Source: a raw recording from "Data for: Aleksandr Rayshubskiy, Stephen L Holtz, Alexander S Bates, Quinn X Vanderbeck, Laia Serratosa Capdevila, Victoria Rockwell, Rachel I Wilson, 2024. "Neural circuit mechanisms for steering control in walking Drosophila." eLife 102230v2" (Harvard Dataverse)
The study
The paper concerns neural circuits for steering in walking Drosophila. This deposit holds 177 two-photon trials of 60.5 s from the central complex of four experimental and four control flies. File names suggest puffs, presumably of ATP, meant to activate P-EN1 neurons through the channel P2X2 while E-PG compass neurons are imaged; controls appear to lack the P-EN1 driver.

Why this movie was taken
It is one trial of that set (experimental fly 17, trial 28), not chosen for its content. Top: green is channel 1, inferred GCaMP6f in E-PG neurons (brighter when calcium rises); magenta is the red detector, source unknown. Bottom: green dF/F of the same field, black-red-yellow-white for 0 to 2.8, baseline each pixel's 20th percentile. 250 frames, 0.2421 s each. Inferred puffs at 4.7, 17.2, 31.4, 42.5 and 54.2 s; substance, dose and site unrecorded. Each frame averages 3 volumes of 16 planes (nominal 4 µm step), so depths overlap. Smoothed, no motion correction: brain movement can alter dF/F. Neuropil not named; orientation and scale unknown; walking not shown.

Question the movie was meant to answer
Does the green signal change over the trial, where in the field, and is any change related in time to the inferred puffs?

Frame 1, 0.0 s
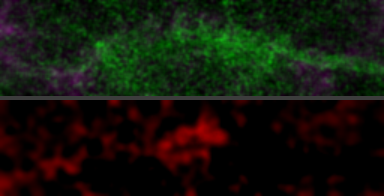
The E-PG neurons are the fly's compass cells. In work on other flies, their dendrites tile the ellipsoid body and their axons reach the protocerebral bridge and the gall [PMC5440168]. Local excitation and broad inhibition hold one calcium bump in the ellipsoid body, copied to both halves of the bridge, that tracks heading. P-EN neurons carry turning signals from the bridge back to the ellipsoid body, offset by about one wedge, and so push the bump around. If the puffs deliver ATP to P-EN1 cells carrying P2X2, they should drive those cells without a real turn, testing whether the compass signal moves.

Here GCaMP6f marks a broad, arched field of E-PG processes around a dimmer centre, with thin fibres near its outer rim and a thicker tract leaving one flank. This fits the ellipsoid body seen obliquely, its lower part outside the field, with axons leaving toward the bridge and gall, though overlapping depths leave the neuropil uncertain. About 4.7 s before the first inferred puff, activity is already uneven: a compact patch near the midline sits moderately above its own baseline, while much of the neighbouring arch, although brighter in raw fluorescence, does not. Raw brightness also depends on how densely processes are packed, so the patch is the better hint of local calcium. It could be an existing heading bump, but brain movement or noise could also contribute, and scattered weak signal outside the arch shows how noisy one frame is.

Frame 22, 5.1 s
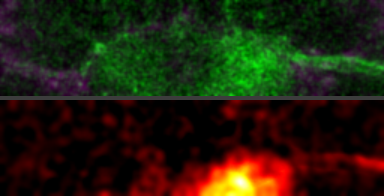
E-PG neurons on one side of the structure have just become strongly active. Calcium there is at baseline at 4.6 s, rises faintly at 4.9 s and is strong by 5.1 s, so the onset follows the inferred puff at 4.7 s almost at once. Before it, the weak midline patch faded by about 1.7 s and only flickered back, so any earlier bump was small or unstable; the last trace goes just as the new activity begins. The new activity is compact, several-fold stronger than that patch, and runs to the field's edge, so its full extent is unknown. A process leaving the same side also brightens, suggesting that the excitation extends along E-PG axons, while the opposite lobe stays near baseline.

This fits P-EN1 cells driving a local set of E-PGs, with inhibition keeping others quiet, but one puff cannot exclude a coincident turn. Raw GCaMP also rises while landmarks in the opposite lobe hold position, making movement an unlikely cause. One strong patch without a mirror-image partner, plus this lateral tract, supports the ellipsoid body rather than the bridge.

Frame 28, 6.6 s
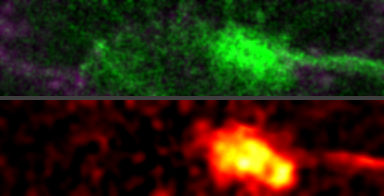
The E-PG population first strengthens its new activity, then passes it to neighbouring processes on the same side. The edge patch peaks at 5.3–5.6 s and fades by 6.1 s. At 6.3 s weaker activity spans the old and new sites, and by 6.6 s E-PGs deeper within the field form a compact, strong patch while the edge region has dimmed. Raw GCaMP shows the same handoff with the opposite lobe and lateral tract nearly in place, so brain movement is a poor explanation.

This resembles one bump travelling along the ring: newly excited wedges probably recruit inhibition that silences the old ones, with GCaMP decay blurring the switch. It favours my ellipsoid-body reading. The lateral process brightens and dims with the first patch, so it probably carries axons of those cells, perhaps toward the gall.

The shift comes about 1.5 s after the inferred puff, so P-EN1 drive, its aftermath or the fly's own turning could cause it.

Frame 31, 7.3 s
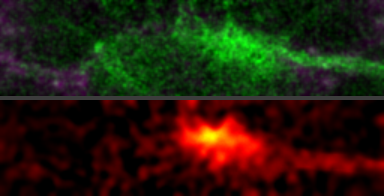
The active E-PG population keeps moving toward the midline, now as a steady slide rather than a handoff between separate sites. The lateral end fades first and is nearly gone by 7.0 s, while processes on the medial flank, dim at 6.6 s, become the strongest part of a weaker patch by 7.3 s. That medial gain means new cells are being recruited, since GCaMP decay alone would only shrink the old patch. Landmarks in the opposite lobe hold position, so movement explains this poorly.

Neighbouring wedges taking over in turn fits a bump travelling round a ring. The drop in peak calcium could reflect waning P-EN1 drive or altered walking, which we cannot see. A thin process above the patch brightens at 6.8–7.0 s, then fades as the bump moves on; it may be a fibre of the briefly active cells.

The lateral tract stays moderately active after the edge patch has gone, so my link to that patch alone was too narrow: it probably carries axons from several wedges.

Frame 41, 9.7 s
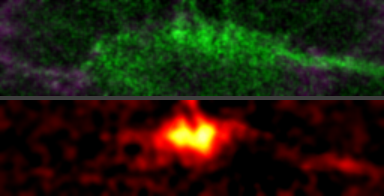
The E-PG bump does not keep sliding. It stalls, weakens and then moves on toward the midline, so my "steady slide" was premature. Activity stays on the same wedges at 7.8 s and drifts slightly back laterally by 8.0–8.5 s as its peak falls. By 9.0 s a weak patch is spreading medially, and by 9.7 s medial E-PGs form a compact, much stronger patch while the lateral wedges fall to near baseline. Recruitment beside silencing again suggests local excitation competing with broad inhibition.

The fine processes above follow the handoff: one over the lateral wedges brightens around 8.0–8.5 s, another over the midline at 9.7 s. Each probably belongs to the E-PGs active below it, perhaps heading for the bridge.

The bump now lies near the weak patch seen at 0 s. In other work, flies often make compensatory turns that return a displaced bump toward its starting position; that could explain this return, but walking is not shown. Five seconds after the inferred puff, direct P-EN1 drive is a less likely cause.

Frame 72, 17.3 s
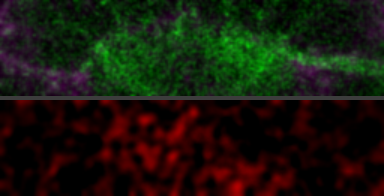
The E-PG population now holds its bump near the midline, but the bump's strength rises and falls. Activity peaks at about 10.0 s, remains strong at 10.9 s and is weak at 12.1–14.5 s. It then returns abruptly from 14.8 s, slightly toward the tract side, and peaks at 15.3–15.6 s at nearly its earlier strength. From there it declines while drifting back across the midline by 16.0–17.0 s. Reappearance at nearly the same wedges suggests that the network kept its heading estimate through weak activity, or that sensory cues restored it. In other flies, bump amplitude rises with walking and turning [PMC5440168], so pauses could explain the fading, but walking is not shown.

The fibre above the midline strengthens with the bump at 15.6–16.0 s, supporting their link; the lateral tract follows less faithfully.

By 17.3 s only a faint midline trace remains, while the edge of the tract-side lobe has just begun to rise. This frame spans the second inferred puff at 17.2 s. Most of the midline loss came earlier, between 15.6 and 17.0 s, so it was not caused by the puff, but the final drop coincides with the new activity and could include inhibition from it.

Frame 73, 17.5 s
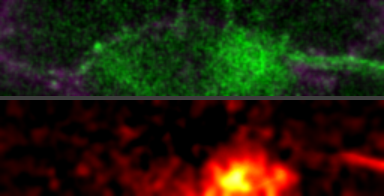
The E-PG population has abruptly switched on a strong, compact bump in the lobe on the tract side, about 0.3 s after the second inferred puff. Calcium there climbs from a faint start at 17.3 s to roughly two or more times above baseline within one frame, which implies a burst of firing in many cells together. The bump appears at its new site without passing through the wedges between, and the midline falls to baseline while the opposite lobe stays near it, so this looks more like a jump than a slide.

The first puff also evoked a patch on this side, at the field's edge and with a similar delay. That repeat makes a coincidental turn less likely and supports P-EN1 cells driving these E-PGs, with inhibition suppressing the rest, although a startle turn or a non-specific effect of the puff would repeat too.

The outer tract also sharpens, because one strand within it brightens while the rest does not. Landmarks in the opposite lobe hold position, so brain movement is a poor explanation. The strand probably carries axons of the newly active cells.

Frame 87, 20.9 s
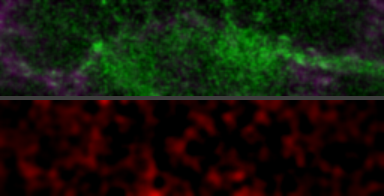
The E-PG burst on the tract side builds, then partly hands over to neighbouring wedges before it dies away. Calcium peaks near 18.0–18.2 s, with the lobe's core reaching the top of the scale while weaker activity spreads toward the midline along the field's edge. The core falls steeply by 18.7 s. Between 19.0 and 19.4 s, wedges away from the field's edge regain calcium while the core keeps falling, so decay of one patch cannot explain the move. Activity then drops within one frame at 19.7 s and is nearly gone by 20.4 s. Midline processes sit at or below baseline during the peak, as inhibition by the bump would predict.

This repeats the first step seen after the first puff, when the edge patch also passed its activity along the arch, but here the bump fades before it nears the midline. A brief excitatory drive that ended would account for the core's fall, with local excitation carrying the bump on for a short time.

One strand of the lateral tract and the nearby bead-like fibres strengthen and fade with the core, supporting spread along axons of these cells. The tract looks narrow at the peak because only that strand is lit. At 20.9 s the bump may be too weak to see, or outside the imaged part, perhaps because the fly has paused.

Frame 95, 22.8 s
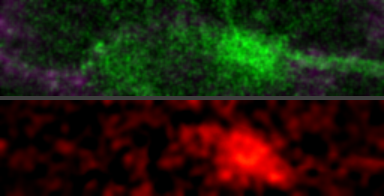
The E-PG bump has come back in the tract-side lobe, on roughly the wedges where the puff-evoked activity died away. The lobe stays near baseline until 21.9 s, then its lower and outer processes become weakly active at 22.1 s. By 22.6–22.8 s a compact core reaches about twice baseline, and weaker activity extends toward the midline. Raw GCaMP brightens with it while the lobe's outline barely moves and the opposite lobe stays dim, so calcium is a better explanation than brain movement.

This rise takes about 0.7 s and comes 5 s after the inferred puff, so direct P-EN1 drive is unlikely. Probably the network kept the displaced heading through a quiet spell and regained amplitude as the fly resumed walking, although a new turn or sensory cue could also have placed the bump here. The medial spread may begin a return toward the midline, but it is too early to tell.

The lateral tract strengthens only modestly and broadly, without the bright narrow strand seen during the burst. Axons from different wedges probably run in different strands, so the tract is not a simple readout of this lobe.

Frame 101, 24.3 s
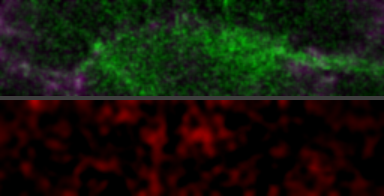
The E-PG bump slides toward the midline and then fades sharply, so the medial spread at 22.8 s was the start of a real shift. By 23.3–23.6 s, activity bridges the old lobe site and more medial wedges. By 23.8 s the outer wedges are dropping out, and at 24.1 s a compact patch remains just on the tract side of the midline. Medial cells hold or gain calcium while lateral cells lose it, which fits neighbouring wedges taking over under shared inhibition rather than decay of one patch.

A medial return has now followed both inferred puffs, by about 5 s and 7 s. That modestly supports compensatory turning, though ordinary turns could do the same.

At 24.3 s only a faint trace stays at the medial site. Firing probably dropped quickly, perhaps as the fly paused. Landmarks in the opposite lobe look unchanged, so a focus shift is not needed to explain the loss.

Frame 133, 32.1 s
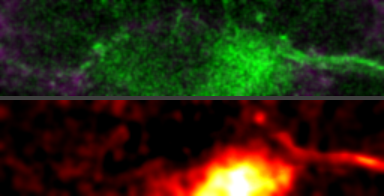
The E-PG population has answered the third inferred puff with another strong burst in the tract-side lobe, absent at 30.9 s, faintly rising at 31.6 s and near the top of the scale at 32.1 s, 0.7 s after the puff. Beforehand the bump flickered. It was weak at 25.0–25.8 s and lost by 26.2 s. At 27.5 s it reappeared at moderate strength between the lobe and the midline, and by 27.9–28.7 s it had shrunk to the medial wedges. It was lost again at 29.4 s, then re-formed at the midline at 29.9–30.1 s, exceeding twice baseline, and was gone by 30.9 s. Midline processes now sit at or below baseline, consistent with inhibition from the new site.

Three bursts on the same side, each soon after a puff, make chance turns an unlikely cause. In other flies, P2X2-driven P-EN cells in one bridge glomerulus pull the bump to a matching ellipsoid-body site, which could be happening here. Because earlier activity was near the midline each time, a fixed target cannot be told from a fixed push.

The lateral tract again narrows as one strand brightens while landmarks hold still, so axons of the driven cells are the likely source rather than puff-linked movement. A startle turn remains possible.

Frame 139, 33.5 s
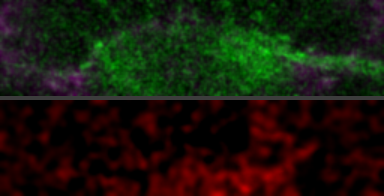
The E-PG burst on the tract side crests and then collapses in place. Calcium peaks at about 32.3 s, 0.9 s after the inferred puff, and stays high at 32.6 s. It then falls steeply, leaving only weak, diffuse activity by 33.5 s. Firing probably dropped sharply around 32.6 s, with GCaMP6f clearance shaping the tail. This decline is faster than after the second puff, suggesting a briefer drive or stronger suppression. The core fades without a clear handoff to neighbouring wedges; the faint signal reaching toward the midline is too weak to call a new bump.

The bright strand of the lateral tract and the small fibre spot above the lobe fade with it, consistent with spread along E-PG axons. The tract broadens as it dims because that strand no longer outshines the rest. Midline processes stay near or below baseline after the burst has faded, so the old site does not simply regain its bump once the new one goes. Whether the network still holds the displaced heading cannot be seen yet.

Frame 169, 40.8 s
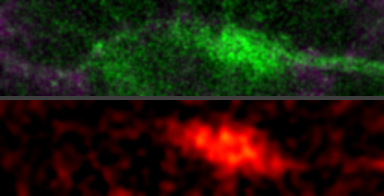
The E-PG bump re-forms twice in the tract-side lobe with no inferred puff to drive it, about 4 s and then 8 s after the third. After only a faint patch deep in the lobe at 34.7 s, activity rises from 35.2 s, peaks at 35.7 s and spans the lobe toward the midline at 36.0 s. A weak remnant lies more medially at 36.9 s and has vanished by 37.2 s. The bump returns in the lobe at 39.4–39.6 s, nearly disappears at 40.1 s, and exceeds twice baseline by 40.8 s. Raw GCaMP follows while landmarks stay put, so calcium explains this better than movement.

Return to nearly the same wedges suggests the network kept or regained a heading through quiet spells, perhaps pauses in walking. By 40.8 s the bump also reaches slightly further medially, hinting at recruitment there, but no clear return to the midline has followed this puff.

Activity in this lobe is therefore not a puff signature by itself; timing and strength are the better evidence. The next puff may now start from a displaced bump, which could help separate a fixed target from a fixed push.

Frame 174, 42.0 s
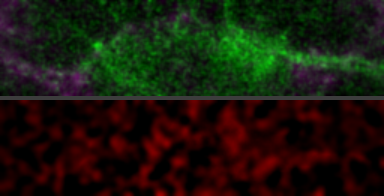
The E-PG bump in the tract-side lobe falls apart before the fourth inferred puff, so the puff cannot be the cause. Calcium is still high at 41.1 s, drops to a faint trace by 41.3 s, partly recovers on the same wedges at 41.5–41.8 s and is lost again by 42.0 s. No neighbouring wedges take over, so the bump loses amplitude without visibly travelling.

A fall in firing, perhaps during a pause, is the likely cause. Each drop takes the signal to about 40–45% within a quarter of a second, little steeper than the fall of the puff-evoked bursts, so GCaMP6f can report it. Landmarks in the opposite lobe keep their position and sharpness through both dips, so a focus shift is not needed. The rebound between them suggests that the E-PGs stopped and restarted firing at one heading.

I expected the next puff to meet a displaced bump; 0.5 s beforehand none is visible, though the network may still hold that heading, so the fixed-target test is weaker.

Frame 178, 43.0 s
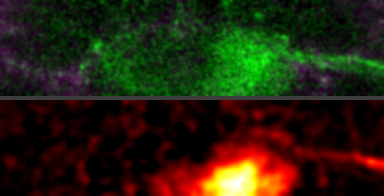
The E-PG population answers the fourth inferred puff with another burst in the tract-side lobe. Calcium there is near baseline at 42.5 s, about twice baseline or more by 42.8 s, and near the top of the scale by 43.0 s. The burst starts in the lobe's deep core at the field's edge, without crossing intermediate wedges, then spreads outward and weakly toward the midline. Its full extent is cut off. Midline processes dim in raw GCaMP, consistent with shared inhibition; any dimming in the opposite lobe is close to the noise.

Four similarly timed responses strengthen the link to the puffs, though a startle turn or non-specific effect could repeat too. The last visible bump was already in this lobe, yet the new burst is centred on the same site as the earlier three rather than clearly pushed further round the ring. That modestly favours P-EN1 drive toward a fixed site, unless the hidden heading had moved during the silence.

One strand of the lateral tract brightens while its neighbour does not and landmarks stay still, so calcium in axons of these cells explains its narrowing better than puff-linked movement.

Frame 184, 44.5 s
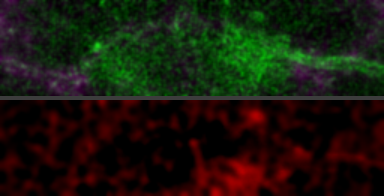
The E-PG burst in the tract-side lobe crests and dies away in place. Calcium peaks at 43.2–43.5 s, about 1 s after the inferred puff, and the strongly active zone widens across neighbouring wedges before shrinking. The main fall comes between 43.7 and 44.2 s, leaving only weak activity by 44.5 s. This timing resembles the third response, so a brief excitatory drive probably ends within about a second and GCaMP6f clearance shapes the tail. No neighbouring wedges have yet taken over, so the bump has not visibly travelled.

The fibre spots above the lobe and the lateral tract stay strong at 43.7 s, when the core has begun to weaken, then fade too. They probably belong to the same E-PGs, with calcium in the axons lagging by about a quarter of a second. The tract is narrowest then because a single strand is lit, and broadens as that strand returns to the level of the rest. The midline and opposite lobe stay at their low level at 44.5 s, so release from inhibition has not yet raised activity elsewhere.

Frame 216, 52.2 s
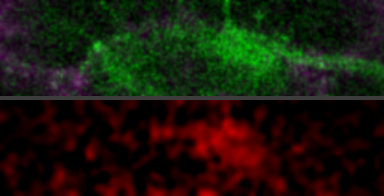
The E-PG bump re-forms after the fourth puff-evoked burst, is nearly lost several times, and then appears closer to the midline without an inferred puff. From the weak deep remnant at 44.5 s, activity grows over successive frames, peaks at 45.4 s and moves outward to the arch's rim and slightly toward the midline by 45.7–45.9 s. It never falls silent on the way, so the bump slid along the lobe rather than jumped, as inner wedges gained calcium while the core did not.

The lobe is near baseline at 47.1 s, flares briefly at 47.4–47.6 s, then shows only faint deep activity at 48.4–50.1 s. At 51.0 s activity returns along the outer rim, and by 51.3–51.8 s a compact bump exceeding twice baseline lies just on the tract side of the midline. By 52.2 s it is weaker and spread back over the lobe. Raw GCaMP rises with each return while landmarks hold still, favouring calcium over movement.

Fluctuating walking could explain the silences, with compensatory turning behind the medial shift, but neither is shown. A bump visible 2 s before the next inferred puff offers another chance to see whether its location affects the response.

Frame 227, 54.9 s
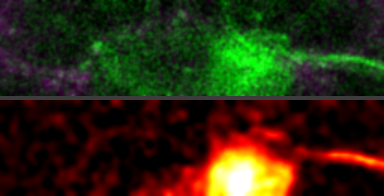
The E-PG population carries a visible bump toward the midline, then abandons it for another strong burst in the tract-side lobe around the fifth inferred puff. Between 52.7 and 53.2 s the lateral wedges fall silent while more medial ones stay active, and the bump holds there, fluctuating, through 53.9 s. At 54.4 s, 0.2 s after the puff, weak activity is centred back toward the lobe, perhaps the start of the response or a natural turn. By 54.9 s calcium reaches the top of the scale in the lobe's deep core, while the medial site is near baseline. Loss of the old bump as the new one grows is what shared inhibition would predict.

Five out of five puffs now precede bursts on this side, all centred on nearly the same wedges. This bump began close to the midline, whereas the last one seen before the fourth puff was in the lobe. Reaching one site from both favours a fixed target over a fixed push, though only modestly, since that earlier bump had faded. The lateral tract again narrows as a single strand lights up, with landmarks still, so it probably carries the driven cells' axons. A startle turn remains possible.

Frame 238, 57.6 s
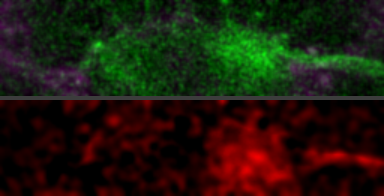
The E-PG burst in the tract-side lobe crests, fades, and then hands over to neighbouring wedges that briefly strengthen again. Calcium is highest at 55.2–55.4 s, about 1 s after the inferred puff, when the deep core also spreads toward the midline along the field's edge. The core falls steeply by 55.9–56.4 s. Wedges away from the field's edge then regain calcium, from 56.4 to a second peak at 56.9 s, while the core stays low and a separate patch persists on the lateral flank. Moderate activity still fills the lobe at 57.6 s.

The same move, from the deep core to wedges further along the arch, followed the second puff, and the first puff's response began that way too. A rebound cannot come from GCaMP6f decay, so the network probably kept the bump going by local excitation after the drive ended, or the fly began to turn. This tail outlasts those after the third and fourth puffs, so the response's side repeats better than its duration. Variable ATP delivery or behaviour could explain that.

The fibre spot above the lobe and the bright strand of the tract outlast the deep core's peak, supporting a slight axonal lag. The tract brightens again with the second peak, supporting an axonal source.

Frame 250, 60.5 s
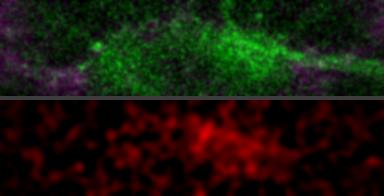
The E-PG bump flickers out, re-forms in the tract-side lobe and then slides toward the midline as it weakens. It drops near baseline at 58.1–58.3 s, with landmarks in the opposite lobe unchanged, so firing probably fell. By 59.0 s, 4.8 s after the inferred puff, calcium exceeds twice baseline, too late for direct P-EN1 drive to be likely. Lateral wedges then fade while medial ones hold or gain through 60.0 s, and the fibre above the wedges just lateral to them brightens at 59.5 s, supporting a link to E-PGs active below. At 60.3 s activity spreads back partly into the lobe, and only a weak trace remains at 60.5 s.

Medial shifts also followed the first, second and fourth puffs, which fits compensatory turning, but only a weak one was seen after the third. Across the trial, all five puffs precede tract-side bursts within about a second. That supports P-EN1 drive, although walking and control trials are needed to exclude startle turns or non-specific effects.

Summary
E-PG compass neurons normally keep one heading bump through local excitation and broad inhibition, and P-EN neurons shift it during turns. Here, in what is probably the ellipsoid body seen obliquely, E-PG activity begins weakly near the midline (0.0 s). All five inferred puffs are followed within about a second by strong calcium bursts centred on nearly the same wedges of the tract-side lobe (peaks at 5.3–5.6, 18.0, 32.3, 43.5 and 55.2 s), while the opposite lobe stays near baseline and midline activity falls. After the first, neighbouring wedges take over toward the midline by 9.7 s, as expected of a travelling bump. The first step of that move, from the deep core to wedges further along the arch, also follows the second puff (19.0–19.4 s), the fourth (44.7–45.7 s) and the fifth (56.6–56.9 s); after the third the burst collapses before a bump re-forms there (35.7 s).

Between puffs the bump weakens, vanishes and re-forms, for example at 15.6, 22.8, 27.5, 29.9, 35.7, 40.8, 45.4, 51.5 and 59.0 s, often then shifting medially (23.3–24.1, 52.7–53.2, 59.0–60.0 s). Competition between wedges fits these exchanges. Pauses in walking and compensatory turning could explain the silences and returns, but walking is not shown.

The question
Largely answered for this trial. Green signal clearly changes, mainly in the tract-side lobe, the midline wedges and one strand of the lateral tract. Strong bursts are time-locked to the inferred puffs: each begins within about 0.4 s, and no comparable rise occurs without one. Landmarks in the opposite lobe and the second detector channel show no puff-linked shift, so calcium, not movement, is the better reading; the tract narrows because one strand lights up, probably axons of the driven cells. Not every rise is puff-linked, as 29.9, 40.8 and 59.0 s show. In one control trial (fly 04), ten puffs gave no consistent rise, whereas in experimental fly 22 the mean rise after six puffs was about five times that at random times. This favours P-EN1 drive over a non-specific effect, though one control fly is little and puff delivery is unrecorded. A turn triggered by P-EN1 activity remains possible.

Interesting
First, the puff appears to call the bump to a fixed site rather than push it a fixed distance. Bursts here share one centre although the bump beforehand was near the midline or, before the fourth puff, last seen in the lobe. In two trials of fly 23, bursts also shared a site, reached from opposite sides. Confidence is moderate. Moving the pipette along the bridge, with dye in it, should move the site if local P-EN1 drive sets it.

Second, after a puff the bump tends to come back along the arch toward the midline, after quiet spells of varying length. The network may keep a displaced heading at undetectable amplitude, and the fly may then turn back. Confidence is low to moderate. Walking records, in light and darkness, would test this.

Third, the lateral tract is strand-specific: bursts light one strand, midline bumps another. E-PG axons from different wedges may stay sorted on the way to the gall. Confidence is moderate for the strands, low for their identity. Labelling single E-PGs would test it.

